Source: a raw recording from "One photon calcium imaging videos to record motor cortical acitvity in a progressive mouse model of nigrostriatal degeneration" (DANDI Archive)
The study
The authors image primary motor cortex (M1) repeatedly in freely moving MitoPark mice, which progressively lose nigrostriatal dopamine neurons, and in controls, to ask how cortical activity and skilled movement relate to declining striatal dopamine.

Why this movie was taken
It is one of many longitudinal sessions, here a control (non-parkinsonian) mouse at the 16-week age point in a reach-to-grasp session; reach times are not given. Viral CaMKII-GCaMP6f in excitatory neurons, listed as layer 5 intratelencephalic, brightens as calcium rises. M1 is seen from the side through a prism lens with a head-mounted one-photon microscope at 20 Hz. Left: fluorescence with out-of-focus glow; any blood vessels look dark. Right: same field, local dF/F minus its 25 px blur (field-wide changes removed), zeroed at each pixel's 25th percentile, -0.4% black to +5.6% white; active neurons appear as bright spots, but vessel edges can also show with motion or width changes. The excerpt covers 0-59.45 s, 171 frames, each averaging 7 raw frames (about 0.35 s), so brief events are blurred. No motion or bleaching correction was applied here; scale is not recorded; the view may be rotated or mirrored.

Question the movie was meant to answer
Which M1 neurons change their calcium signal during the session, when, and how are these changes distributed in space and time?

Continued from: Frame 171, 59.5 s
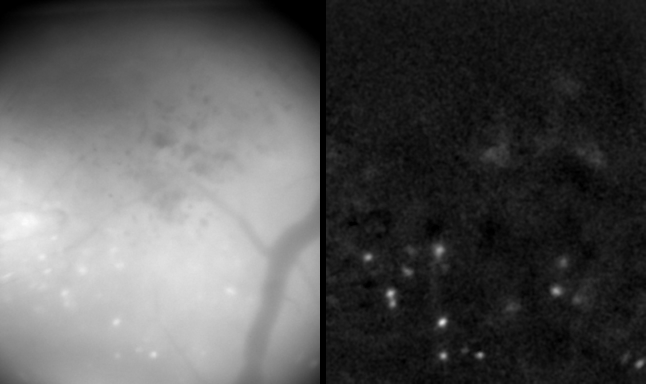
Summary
M1 excitatory neurons, listed as layer 5 intratelencephalic, admit calcium when they spike, so GCaMP6f brightens their somata. Signals that climb or persist for seconds probably reflect repeated firing, followed by tapering as calcium is cleared. About half a dozen cells were active at 0 s. Activity then passed between cluster neurons in staggered bouts, with one cell dominating at 2-5 s and several joining within about a second near 11 s. Higher cluster cells and a neuron beside the large vessel were prominent at 15 s. The low cell fired strongly near 19, 24, 30 and 36-41 s, then fell silent by about 52 s; the cell beside it fired near 13, 17, 45.5, 55.6 and 58.1 s. The isolated lowest neuron fired briefly near 13 and 20.5 s, strongly from 26-27 s with fresh bursts near 33 and 39.5 s, and again from 49 s with a reload near 53.6 s, declining by 59.5 s. Most handovers were between individual cells, although a few neighbours rose together. Some thin processes, probably dendrites, lit up with somata and often faded first. The dF/F would remove a field-wide event; the raw field showed only a slow dip of about 3% near 26 s, close to a time when the vessel also darkened, which fits blood volume better than firing.

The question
Partly answered. The movie shows which visible neurons changed and roughly when: recurrent cells lie mainly in the bright cluster, with others toward the vessel and in the lower field. Comparing 0.0, 15.0, 24.1, 40.9 and 59.5 s shows changing membership with returns to the same positions, including the compact neuron near the vessel. Bouts were mostly staggered, with some shared onsets near 11, 37 and 58.1 s. Across about 40 sources and 115 onsets, however, coincidences were no commoner than when each cell's timing was shifted at random; only joint events of about eight cells would have stood out clearly. Averaging hides spike order, saturation hides peaks and reloads, and movement, largest near 22 s, makes weak and diffuse signals uncertain. Silent cells cannot be counted. Without reach times or a MitoPark comparison, links to movement or dopamine remain untested.

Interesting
1. Activity is centred higher in the cluster for the first 20 s and mostly lower after about 24 s, with a partial return of higher cells near 42-46 s. This could reflect a change in behaviour or network state. A focus shift is less likely because tissue sharpness and position stayed steady. Confidence is moderate that the pattern changed, low on its cause. Test with motion-corrected traces, synchronized behaviour video and more sessions.

2. The isolated lowest neuron looks steadily bright from 49.7 s to beyond 55.6 s, but its uncapped raw signal falls by about 40% and then steps up near 53.6 s. Repeated bursts separated by decays of seconds fit better than constant firing; the slow decays could mean tapering firing or slow calcium clearance in a strongly expressing cell. Confidence in separate bursts is moderate to high, in the cause of slow decay low. Test with simultaneous electrophysiology and expression measurements.

3. Neighbours sometimes share an onset, as with the isolated lowest neuron and the small cell above it at 48.6-49.7 s. Common input followed by cell-specific firing is possible, but the shuffle comparison gives no support beyond coincidence in this minute. Confidence is low. Test by comparing repeated onsets with time-shuffled traces over whole sessions at the full 20 Hz, then imaging or perturbing candidate inputs.

